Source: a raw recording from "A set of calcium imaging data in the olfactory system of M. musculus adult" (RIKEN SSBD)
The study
The authors use in vivo two-photon GCaMP imaging in adult mice, from sensory neurons to mitral/tufted cells of the olfactory bulb, to compare activity during nasal airflow and during odors at several dilutions.

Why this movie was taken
It is one trial of a concentration series that includes amyl acetate and ethyl hexanoate; the file name suggests this is the blank (no odor). The mouse is tracheotomized, with artificial sniffing, one cycle per 0.6 s (inferred). GCaMP3, brighter when calcium rises, is in mitral/tufted cells, probably dendrites in glomeruli (inferred). Both panels show the same 509 x 24 µm strip, 0.66 µm per pixel. Top, gray: fluorescence, lightly smoothed. Bottom: dF/F against the mean of 48-53 s, 4 µm blur: black no change, red +30%, yellow +80%, white +150% or more, blue -25%, cyan -50%. Detector offset is not subtracted. Each of 207 frames averages 3 scans, 0.106 s apart, covering 48.0 to 69.8 s of a 73 s recording. Stimulus times are not recorded; odor onset in the matching odor trials is inferred at about 55 s. No motion or bleaching correction, so shifts or drift can mimic signal.

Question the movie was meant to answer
Does fluorescence in this strip change over time during artificial sniffing without odor, and if so where and when?

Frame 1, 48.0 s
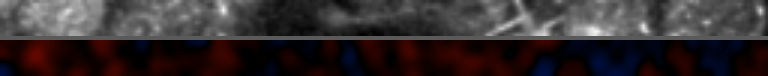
Mitral and tufted cells, the output neurons of the olfactory bulb, send apical dendrites into glomeruli, where each tuft receives input from sensory neurons expressing one odorant receptor. Sensory axons release glutamate there, and depolarization lets calcium into the dendrites, which GCaMP3 reports; periglomerular and other local interneurons restrain this drive. In other work, sensory neurons also respond to the pressure of airflow, so sniffing alone can rhythmically drive some glomeruli. With breathing diverted through the tracheotomy, the experimenter controls nasal flow, and this probable blank trial asks what these cells do without odor.

The rounded, finely textured patch near one end, about 55 µm across, is probably a glomerular tuft. Similar speckled neuropil lies beside it and at the far end, separated by a dim zone where the dendrites glow weakly at rest. Bright branching processes at the edge of that zone are probably dendrites cut lengthwise.

The cells are near their resting calcium level. The tuft-like patch is only about 5% above its baseline, with spots near 10%, and parts of the far neuropil are slightly below. This could be sniff-phase or spontaneous activity, but noise or a small tissue shift would look the same, and one frame, itself part of the baseline period, cannot separate them.

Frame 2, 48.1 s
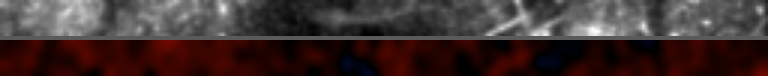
The mitral and tufted dendrites remain close to resting calcium, but GCaMP3 fluorescence is now above baseline, by about 4-8%, along most of the strip. The far neuropil has gone from baseline to about 5% above it within a single 0.1 s step, and the neuropil beside the tuft-like patch has risen from about 3% to 8%. The patch no longer stands out, so its earlier small excess was probably not activity particular to that glomerulus.

A sniff could raise calcium in several glomeruli together, and GCaMP3 can begin to brighten within about 100 ms. In other work, airflow drove sensory axons in about half of the glomeruli, and the airflow-responsive mitral dendrites reached about 80% of them [PMC13116878], so a wide rise is not surprising. One step cannot exclude a small focus change. However, in odor trials from this same mouse, a fluctuation of this size nearly disappears from glomeruli whose fluorescence the odor lowers and returns afterwards. Movement would not do that, so sniff drive is the better explanation. It should recur about every 0.6 s.

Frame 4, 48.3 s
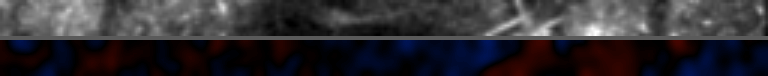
The mitral and tufted dendrites show no sustained calcium rise: the strip-wide excess faded within 0.2 s. The tuft-like patch and its neighbouring neuropil are back near baseline, while the dim zone and the far end average 2-3% below it. GCaMP3 is fast enough to report such a fall. The purified protein loses half its signal in roughly 0.1 s at body temperature [PMC4630588], and in ethyl hexanoate trials from this mouse a driven glomerulus loses about a third of its response within 0.3 s between sniffs. The speed of the fall therefore does not argue against calcium.

The neuropil just beyond the branching dendrites behaved a little differently. It was highest at 48.2 s, about 8%, one frame after most of the strip, and is still 4% up while its surroundings dip. This would fit a glomerulus with a longer sniff latency, but a single peak is not enough to show that. If airflow drives this neuropil, its rise should return near 48.8 s.

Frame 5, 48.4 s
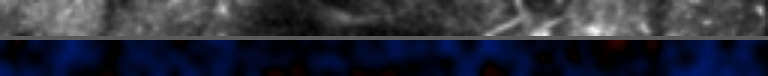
The mitral and tufted dendrites show no lasting activation; GCaMP3 fluorescence has slipped to about 4-7% below baseline along most of the strip. The tuft-like patch and its neighbouring neuropil, near baseline 0.1 s ago, have now joined the dip. The neuropil beyond the branching dendrites has lost its small excess but is barely below baseline, the last to fall.

This low comes about 0.3 s after the strip-wide high, half of the inferred sniff cycle, so a trough between sniffs is likely: the airflow-driven input lapses and dendritic calcium relaxes. Periglomerular inhibition could also lower dendritic calcium, but it would hardly be expected to act equally on separate glomeruli. The branching dendrites hold their position to within a fraction of a micrometre, so sideways movement is too small to explain the dip; a slight depth change is harder to exclude. A return near 48.7 s would support the sniff.

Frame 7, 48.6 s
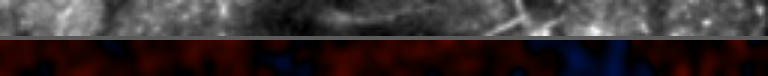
Mitral and tufted dendrites are probably being driven by the next sniff: GCaMP3 fluorescence has swung from about 5% below baseline to about 3-5% above it along most of the strip. The dim zone recovered first, at 48.5 s, while most of the tuft-like patch and the far neuropil stayed low until 48.6 s. Glomeruli need not follow a sniff in order of brightness. In other work, sniff-linked input to different glomeruli is spread over roughly 100 ms [PMC8059884], and the dim zone also leads, by about 0.06 s, before odor in other trials from this mouse.

The neuropil just beyond the branching dendrites is later than the rest: it reached its low at 48.5 s, one frame after the others, and is still about 3% down. A uniform brightness fluctuation cannot produce such an order. A fixed difference in sniff latency explains both its late fall and its late recovery, without local inhibition.

This second strip-wide high follows the first by about 0.5 s, which at 0.1 s sampling is compatible with one 0.6 s sniff cycle.

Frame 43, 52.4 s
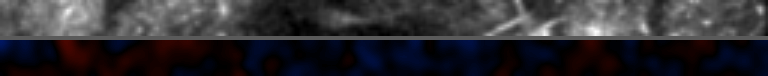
The mitral and tufted dendrites have not changed their resting calcium state after roughly six sniff cycles. GCaMP3 fluorescence still lies within about 10% of baseline, with the tuft-like patch slightly above it and the dim zone slightly below, and the dendrites keep their arrangement. Repeated airflow has therefore produced no visible build-up of calcium, although this interval is itself part of the baseline.

What persists is a regular rise and fall, repeating every 0.60 s in every part of the strip, by about 5-7% either side of the mean in the brighter neuropil. In the latest trough the strip fell to 7-9% below baseline at 52.0 s, and the patch recovered by 52.2 s. The dim zone began recovering first, at 52.1 s, as it did at 48.5 s, while the neuropil beyond the branching dendrites stayed low until about 52.2 s. Its earlier lateness was therefore a stable delay. A steady order among neighbouring glomeruli, with almost no sideways movement of the tissue, fits sniff-locked calcium with a latency particular to each glomerulus. It probably comes from mechanosensitive sensory neurons, though ambient odor drawn in with each sniff would look the same.

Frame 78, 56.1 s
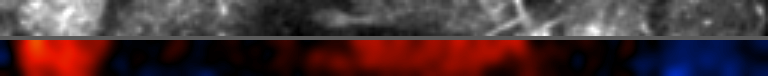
Mitral and tufted dendrites in two separate territories are now active on top of the sniff rhythm. Both jumped within about one frame at 55.2 s. GCaMP3 fluorescence in the tuft-like patch stayed at least 23% above baseline through the latest cycle, peaking near 50% on average at 55.8 s, with its hottest part above 65%, and a sharp edge that fits one glomerulus. The half of the dim zone nearest the branching dendrites, about 120 µm across, averaged about 20-25% and peaked near 30%, so this zone holds responsive dendrites, perhaps a large glomerulus or more than one, that are merely dim at rest.

The neuropil between them stayed near baseline on average and kept only its usual sniff rhythm, so movement cannot explain this pattern.

Steady sniffing had not produced this, so a new input is likely. In odor trials from this mouse the patch also brightens soon after 55 s, but more weakly, while the glomeruli that dominate those trials, beyond the branching dendrites for ethyl hexanoate and beside the patch for amyl acetate, stay near baseline here. Contamination by either odor is therefore unlikely, and the blank label fits. A flow change at valve switching, or a trace odor in the blank line, is a better guess. The far end has slipped about 6% low. It does so in all the odor trials too, so this is a stimulus-linked loss of drive rather than drift. It could be lateral inhibition, but weaker sensory release is as likely: in other work suppressed mitral/tufted calcium nearly always came with reduced glutamate input [PMC8059884].

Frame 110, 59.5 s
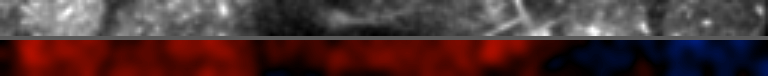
The mitral and tufted dendrites still hold extra calcium, but the response has weakened about 4 s after onset. Averaged over the latest cycle, GCaMP3 fluorescence in the tuft-like patch is about 11% above baseline, a third of its earlier level, and the responsive half of the dim zone is near 10%, about half of its own. At the cycle's low point, 59.2 s, only the patch's outer part and the dim zone stayed clearly above baseline, so a weak local response persists. Receptor adaptation, presynaptic inhibition or a fading stimulus could explain the decline. The sniff rhythm rides on it and is about a third larger in the patch than before onset, as if each sniff renews the input.

The neuropil between them, previously flat, has averaged about 5-6% above baseline since about 57.4 s, several times its earlier cycle-to-cycle variation. It still swings from slightly below baseline to about 12%, so the current even glow is a high phase on top of a small late rise. In the ethyl hexanoate trials this neuropil dims instead, so the rise belongs to this trial and may reflect weak input or lifted inhibition. The patch's outer part and the dim zone rose first, at 59.3 s, and this neuropil followed at 59.4 s, the same order as at rest, which fits fixed sniff latencies.

The far end remains about 8% low, and its sniff rhythm is about a fifth smaller than before, which fits reduced drive or inhibition better than drift.

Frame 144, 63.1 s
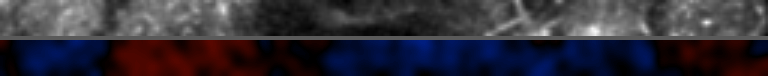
The response has ended in both active territories, and their mitral and tufted dendrites now sit below their pre-response level. The dim zone, still about 7% above baseline at 61.0 s, fell to 8% below it by 62.2 s, and the patch fell alongside. Through the latest cycle, GCaMP3 fluorescence in both averages about 10% below baseline. The neuropil between them swings either side of baseline, reaching about +8% at 63.0-63.1 s while the patch beside it stays low. The shared low at 62.8 s is the usual sniff trough; averaged over sniffs, the undershoot matches the earlier response map almost exactly.

In ethyl hexanoate trials from this mouse the odor-driven glomerulus shuts off at about 61.3-61.9 s, so the input here has probably stopped on the same schedule rather than only adapting away. Inhibition from local interneurons, reduced transmitter release from sensory axons or adapted receptors may be holding these dendrites below their airflow-driven resting calcium. The sniff rhythm continues in both territories, so some airflow drive still reaches them. The dim zone dips after odor in those trials too, which makes a lasting focus change unlikely.

Just before the shut-off, the neuropil beyond the branching dendrites brightened briefly, to about 16% at 61.3-61.4 s, its largest rise so far, then fell back. This may be a brief rebound or weak input, but its resting level wanders and it happened once.

The far end has recovered from about 8% low to near baseline as the stimulus ended. This fits a stimulus-linked loss of drive or inhibition that then lifted.

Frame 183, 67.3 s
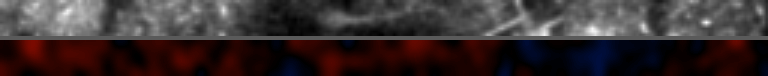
The mitral and tufted dendrites have returned to their resting calcium state, and the undershoot that followed the response has lifted. Averaged over the latest cycle, GCaMP3 fluorescence in the tuft-like patch and in the responsive half of the dim zone is within about 2% of baseline, up from roughly 10% below. The neuropil between them and the far end also average near baseline. The undershoot faded gradually over about 4 s, through about 5% at 65 s, without any matching shift of the tissue, so lasting focus change or bleaching is a weak explanation; fading interneuron inhibition, or recovery of sensory-axon release or receptors, would fit.

What remains is the baseline sniff rhythm, at its earlier size: most of the strip dips 7-9% at 66.9-67.0 s, and the dim zone and the patch's outer part recover first, at 67.2 s. The neuropil beyond the branching dendrites lags in both directions, still slightly high at 66.8 s and still low now. The same order held before the response, as expected if each glomerulus has its own sniff latency.

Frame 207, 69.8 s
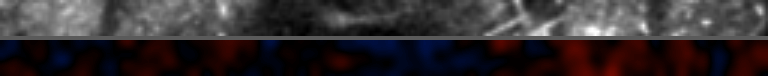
The mitral and tufted dendrites have stayed at rest since 67.3 s. Averaged over each cycle, GCaMP3 fluorescence is within about 4% of baseline in both formerly active territories, so neither the response nor the undershoot has returned.

Only the sniff rhythm continues: most of the strip falls to about 7-10% below baseline at 69.4 s, rises to about 4-7% above it at 69.7 s, then slips back. The neuropil beyond the branching dendrites again lags, still high at 69.3 s and now. The lows at 48.4, 52.0, 59.2, 62.8, about 67.0 and 69.4 s fall on a steady 0.60 s cycle. Such a steady rhythm, with delays that differ between glomeruli and stay the same, is best explained by airflow driving each glomerulus at its own latency; a small depth movement could still add to it.

Overall, one transient response in two territories stands out from this rhythm, peaking near 55.8 s. Its localization and timing suggest a sensory input that came with the blank stimulus, but its cause remains unproven.

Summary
Sensory axons drive mitral and tufted dendrites in glomeruli, local interneurons restrain that drive, and GCaMP3 reports the resulting dendritic calcium. Throughout, the dendrites rise and fall every 0.60 s, by about 5-7% either side of the mean in most of the strip, with delays that differ between glomeruli by up to about 0.13 s and stay the same. From 48.0 to about 55.1 s this rhythm was the only change, and calcium did not build up. At about 55.2 s calcium in the tuft-like patch rose abruptly and peaked near 55.8 s at about 50% on average. Part of the dim zone, about 120 µm across, also rose, to about 30%, while the neuropil between them averaged near baseline, then sat about 5% up from 57.4 to 60.4 s. The response declined to 4-7% by 61.0 s, then dropped below baseline. An undershoot of about 10% in the same two territories followed, deepest around 62-63.5 s, and had lifted by 67.3 s. The far end averaged 6-8% low during the response and was near baseline by 62.8 s. The dendrites were then at rest until 69.8 s. These percentages understate the true changes, because the detector offset is not subtracted. A sensory input lasting about 6 s, adapting and followed by inhibition or reduced release, would explain this, but none of these was measured.

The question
Yes, in two ways. First, the whole strip follows the artificial sniff. This is mostly calcium rather than movement: tissue shifts sideways by almost nothing at the sniff rate, delays follow glomeruli, and in odor trials from the same mouse the rhythm nearly vanishes in glomeruli the odor suppresses. Its likely source is mechanosensitive sensory input, since in other work airflow drives sensory axons in about half of the glomeruli [PMC13116878]. A small depth movement may still contribute. Second, two territories, the tuft-like patch and the half of the dim zone nearest the branching dendrites, brighten from about 55.2 s, fall through baseline near 61.5 s and then undershoot. The 56.1, 59.5 and 63.1 s frames show this; 52.4 and 69.8 s show rest before and after. The pattern is not that of ethyl hexanoate or amyl acetate, whose strongest glomeruli stay near baseline here, so the blank label fits. The timing matches odor onset and offset in the other trials, so the blank stimulus itself, through a flow change or a trace odor in its line, probably caused the response. Stimulus times are not recorded, so this is not proven.

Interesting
1. The patch's decay carries bumps 0.6 s apart, the resting sniff rhythm enlarged: its amplitude is nearly doubled in the first 2 s and about a third above rest from 57 to 61 s. Receptor input may be renewed by each sniff while it adapts. Confidence is high for the timing and moderate for the cause. Changing the sniff rate while imaging a calcium-insensitive red marker would test it.

2. The undershoot copies the response map and begins when the odor-driven glomerulus shuts off in other trials, and the dim zone also dips after ethyl hexanoate. Interneuron inhibition, reduced axonal release or receptor adaptation could cause it. Confidence that it is biological is fairly high. Imaging of sensory axons, and local GABA-A or GABA-B blockers, would separate these.

3. The far end is low while distant territories are active, its sniff rhythm shrinks, and it recovers as they fall silent. It does the same, more strongly, in all four odor trials examined, so drift is unlikely. Lateral inhibition between glomeruli is possible, but in other work suppression of mitral/tufted calcium nearly always came with less glutamate input [PMC8059884], so reduced sensory release may be the cause. Imaging glutamate and calcium together, with and without silencing of short-axon cells, would test it.

